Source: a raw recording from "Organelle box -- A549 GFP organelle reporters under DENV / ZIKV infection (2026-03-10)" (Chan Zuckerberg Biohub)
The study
Live human lung adenocarcinoma A549 cells, each well carrying one GFP-tagged organelle marker, were imaged in 3D every 6 h on a spinning-disk confocal in two uninfected wells, one dengue-virus well and one Zika-virus well.

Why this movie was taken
It is one field of many in a systematic collection for comparing organelles and cell shape across conditions; it was not chosen for what it shows and may be uneventful. This field is from Zika well D1. Left: GFP-NPM1, a nucleolus marker (maximum projection, which may not span the whole cell depth; gamma 0.7; brightest parts can saturate). Right: label-free phase, one plane, reconstructed from brightfield. Four frames, at 0, 6, 12 and 18 h after the first; filming began a few hours after virus was added (exact delay and dose not given). 0.353 µm per pixel. No channel shows which cells are infected. Cells can move, divide or detach unseen between frames. Contrast is fixed; bleaching, drift and focus are uncorrected. Fields from one well may overlap and are not independent replicates.

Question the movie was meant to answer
Do the NPM1-GFP signal and the cells' number and appearance in phase change over 18 h in a Zika-exposed well, and if so, how, compared with uninfected and dengue wells?

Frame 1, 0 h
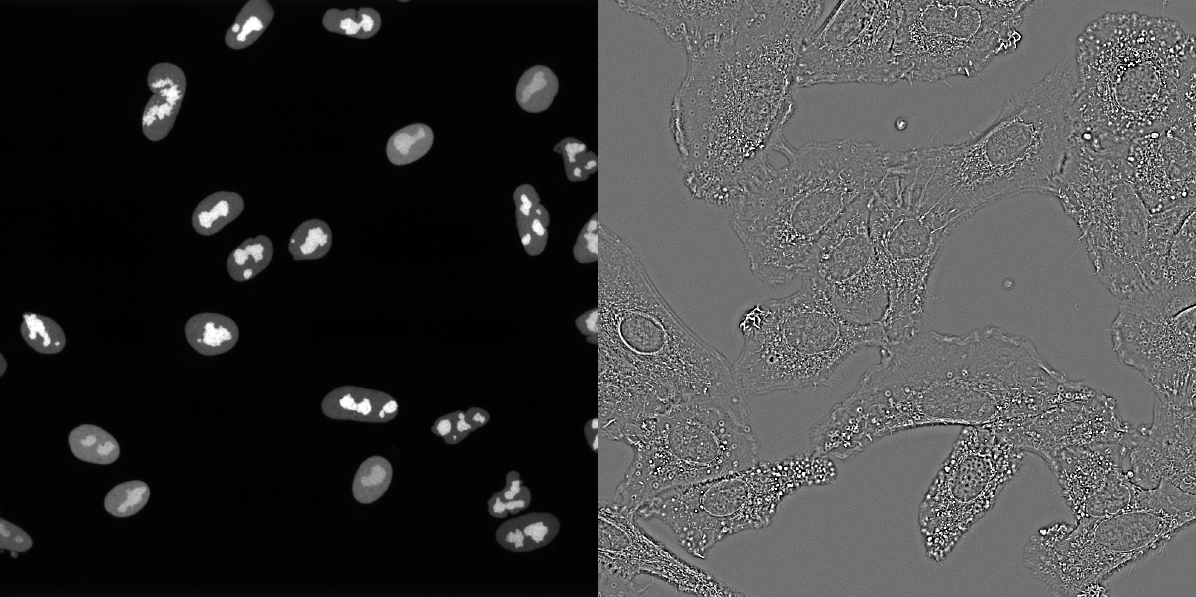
These A549 lung epithelial cells carry GFP-tagged NPM1, a protein concentrated in the nucleolus's granular component, where ribosomal subunits mature. NPM1 helps form this liquid-like condensate by binding rRNA and partner proteins, and exchanges with a more dilute nucleoplasmic pool. When rRNA synthesis falters, nucleoli commonly round up or release NPM1. Zika replicates on ER membranes in the cytoplasm, but flavivirus capsid protein can also enter nucleoli, and in related viruses it binds NPM1. The experiment asks whether exposure disturbs this compartment or the cells themselves.

At this point most nuclei hold one to a few large, lobed nucleoli above a faint nucleoplasmic pool, an organization consistent with active ribosome production. About five nuclei have weaker nucleoli and relatively more nucleoplasmic NPM1. They might express less reporter or hold it less tightly in nucleoli; early infection is only one possibility, and saturation limits comparison with the brightest nucleoli. Several nuclei are bent or lobed, which need not be viral.

In phase, the cells are flat and attached, with ruffled edges and open space between groups. Some, notably one at the upper right, are rich in granules or vesicles, perhaps lipid droplets or endosomes. No cell is clearly rounded for mitosis or dying. Virus is already present, so this is not a pre-infection baseline.

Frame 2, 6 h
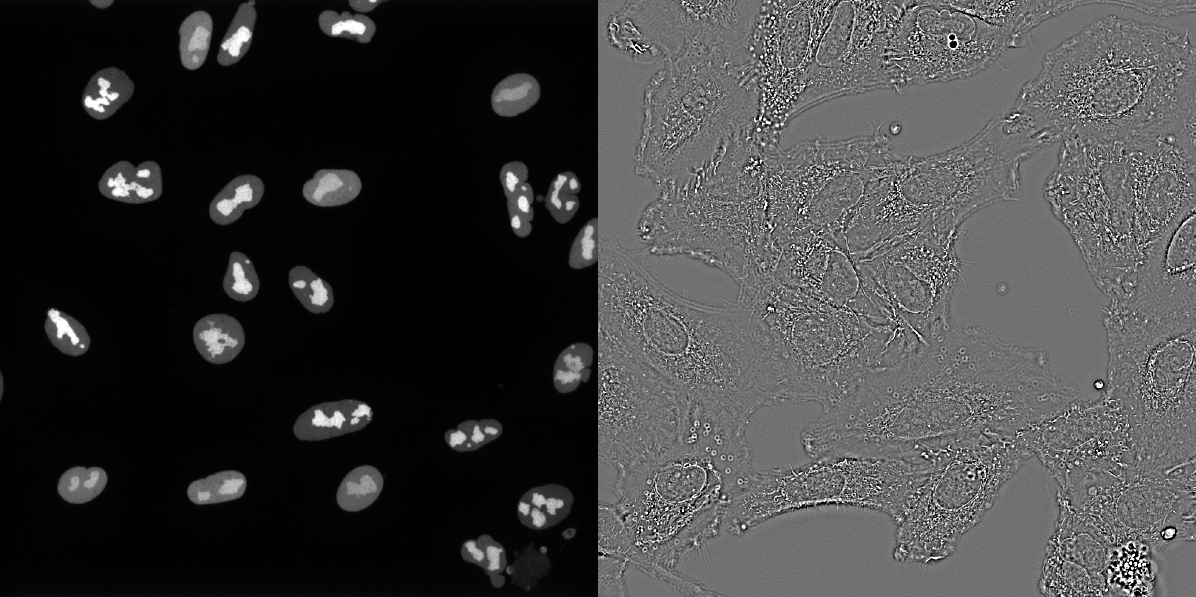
Most cells keep their nucleolar organization while they crawl and spread. NPM1 stays in large, lobed nucleoli, without the general rounding or release expected if rRNA synthesis failed across the population. Recognizable weak-signal nuclei, such as the lower-left pair, still have distinct nucleoli and a similar nucleoplasmic pool. That favours stable differences in reporter level or partitioning and weakens early infection as the explanation.

One central nucleus differs: it has become rounder and about a tenth larger, and its nucleolus is broader, more ragged and at least a quarter dimmer. Its nucleoplasmic NPM1 has not risen, so NPM1 is not visibly escaping. The granular component may be spreading or loosening through stress, infection or approach to mitosis; a change in nuclear depth could produce the same look.

At lower right, a compact, coarsely granular cell is probably dying. Its NPM1 signal is faint and diffuse, with no nucleolus. Its origin is uncertain, and one death does not establish a viral effect. The granule-rich upper-right cell now looks smoother, perhaps from vesicle turnover or a different focal plane. Nuclear number is roughly unchanged.

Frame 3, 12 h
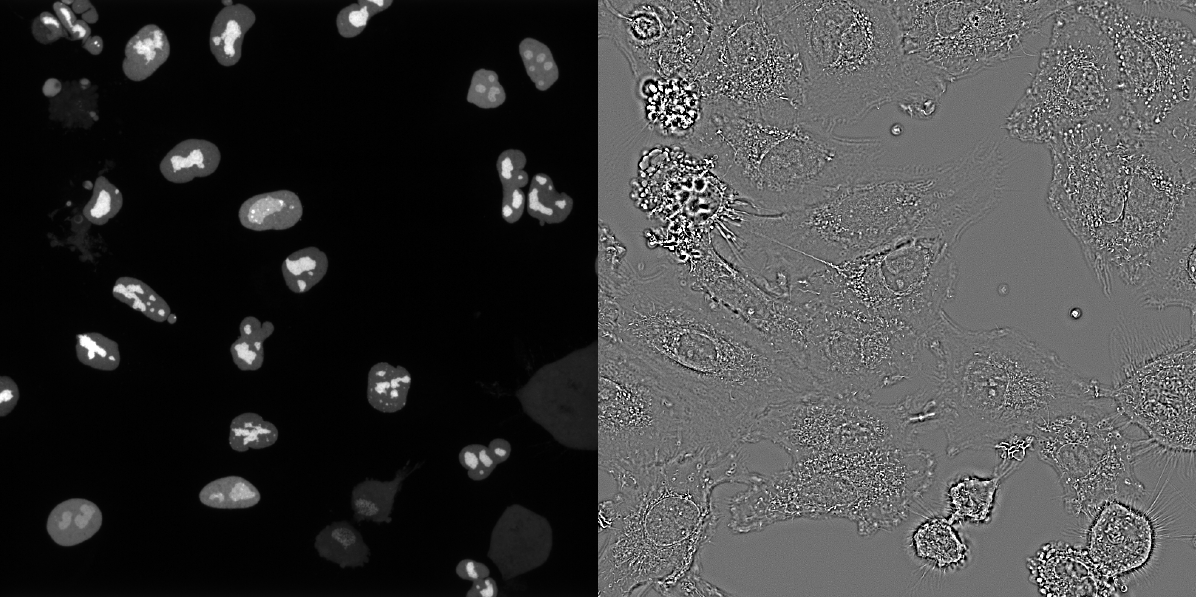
Cells are now cycling and dying side by side. Two rounded cells at the right and lower right, anchored by radial retraction fibres, are almost certainly in mitosis: their nucleoli have dissolved and NPM1 has spread thinly through the whole cell, as expected when Cdk1 shuts down rRNA synthesis. To their left, two small joined cells have faint NPM1 gathering in their nuclei, probably daughters rebuilding them after division. At upper right, one dim nucleus has been replaced by two equally dim ones with several small round nucleoli, the likely result of another division, which supports a cell-inherited reporter level. Cell-cycle entry is therefore not blocked across the field.

Three cells have contracted into coarsely granular masses, and they differ. The upper one at upper left has only faint, dispersed NPM1 and is probably dead or dying. The larger one below it is packed with vesicles and pulls on retraction fibres, yet its nucleus keeps a bright nucleolus; faint tatters of NPM1 beside it may be a neighbour's remains. The one at lower right also overlies lobed nuclei with intact nucleoli. Some cells are therefore probably contracting without first losing nucleolar NPM1.

A few other nuclei are more deeply lobed or budded, and one weak-signal nucleus has gained bright specks in its large nucleolus without releasing NPM1. Faulty division could shape the lobes. So could infection: in another human cell line, Zika's compact ER compartment bends the nucleus beside it (PMC8699624). Neither is shown here. The central rounded nucleus cannot be followed confidently.

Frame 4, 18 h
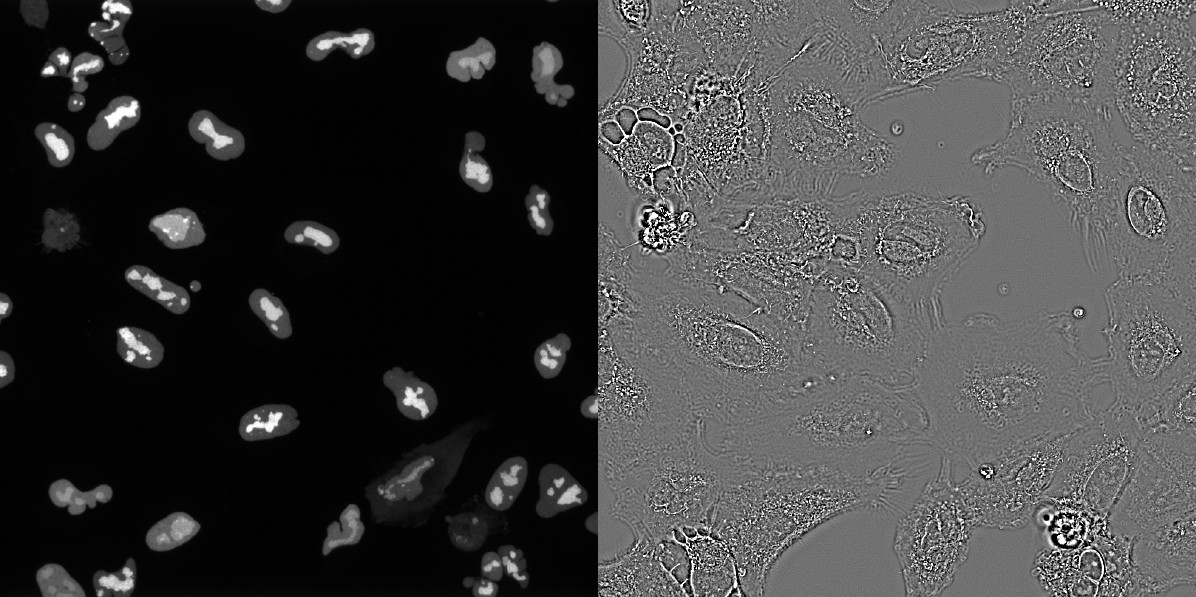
The nuclei themselves are now changing shape. Deeply indented, budded or fragmented nuclei have risen to roughly a third of those fully in view, and small NPM1-containing fragments cluster at upper left and lower right. The dim upper-right pair is among them, although its nucleoli are now larger and fewer, probably fused. The smooth dim nucleus at lower left has given way to a string of linked lobes, with another dim nucleus at the field edge, so interphase distortion and uneven division both fit. Viral ER compartments pressing on nuclei remain a third possibility.

Two cells, at upper left and lower left, are filling with large, clear vacuoles packed around nuclei that keep bright nucleoli. The upper one is probably the vesicle-packed cell that had contracted by 12 h, since its nucleus matches in size, brightness and nucleolar pattern. Zika can swell the ER into vacuoles during a paraptosis-like death in other cells (PMC6971992), but swollen endosomes or unrelated stress could look similar.

Division continues to completion: both rounded mitotic cells are gone, and flat cells with rebuilt nucleoli occupy their places, probably their daughters. One likely daughter of the earlier joined pair has spread, yet its cytoplasm still holds NPM1 at over half the level seen in those joined cells, around a misshapen nucleus. Poor import, a leaky envelope or a more recent division could explain it.

The speckled nucleus keeps its enlarged nucleolus and its specks. Contracted, granular cells at upper left and lower right are probably dying or dead. Most nucleoli remain intact, so there is no field-wide NPM1 loss.

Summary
In these A549 cells, NPM1 condenses with rRNA into the nucleolus's granular layer and exchanges with a dilute nucleoplasmic pool, so its distribution reports on ribosome production and the cell cycle. At 0 and 6 h the cells crawl and spread while most keep large, lobed nucleoli. A weaker-signal minority keeps its pattern; such nuclei are common in an uninfected field too, so this probably reflects reporter level or partitioning rather than infection. By 6 h one cell is probably dying.

At 12 h two rounded cells have dispersed their NPM1, almost certainly in mitosis, and two small joined cells are probably rebuilding nuclei. A dim pair at the upper right with many small nucleoli likely comes from another division; by 18 h its nucleoli are fewer and larger, as expected if they fuse.

Contracted, granular cells recur from 6 h, some with nucleoli still intact. Deeply lobed or fragmented nuclei become common at 18 h, when two cells carry large vacuoles. Bright nucleoli persist in most survivors.

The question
Mostly for this field, only tentatively for Zika. NPM1 shows no field-wide loss: the median nucleolus-to-nucleoplasm ratio stays near 5, as in two of the uninfected fields and the dengue field; a third uninfected field is lower because weak-signal nuclei are so common in it. Dispersal at 12 h is explained by mitosis, and a few faint masses by death. Visible nuclei, including edge ones, rise from about 24 to just over 30; uninfected fields also rise (13 to 19, 16 to 20 and 17 to 30), so growth is not obviously blocked. Granular, faint cells occur without virus as well.

Nuclear shape differs most. At 18 h about 9 of 24 nuclear objects here are deeply concave, against 1 of 17 at 0 h. A second Zika field reaches about a third and a dengue field 3 of 16, while three uninfected fields give 4 of 52, two of which are touching pairs. Large clear vacuoles were not seen in those uninfected or dengue fields. These are few fields, with one well per virus, no infection marker and a first frame after virus addition, so a Zika effect is plausible but not established.

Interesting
1. Two cells at 18 h fill with clear vacuoles while their nucleoli stay bright; one had probably contracted by 12 h. This could be Zika-driven ER swelling (PMC6971992) that spares nucleolar organization, or swollen endosomes. The vacuoles are certain; their cause is not. Viral envelope staining with ER and endosome markers would separate these.

2. Nuclei become lobed, budded and fragmented, chiefly between 12 and 18 h here, and more in both Zika fields than without virus. A viral ER compartment can bend the nucleus (PMC8699624), and Zika causes lagging chromosomes and micronuclei in neural progenitors (PMC5180086); lamina damage is another route. I am fairly confident of the trend, not the cause. Histone, lamin and ER imaging every few minutes, with viral staining, would test it.

3. One spread cell at lower right keeps much NPM1 in its cytoplasm at 18 h, around a misshapen nucleus. If it is a daughter of a 12 h cell, nuclear import or envelope sealing may have failed, and the Zika protease can attack nuclear pores (PMC7354628). An uninfected cell also shows a fainter cytoplasmic pool that could follow recent division, so confidence is low to moderate. An NLS import reporter, with viral staining, would help.

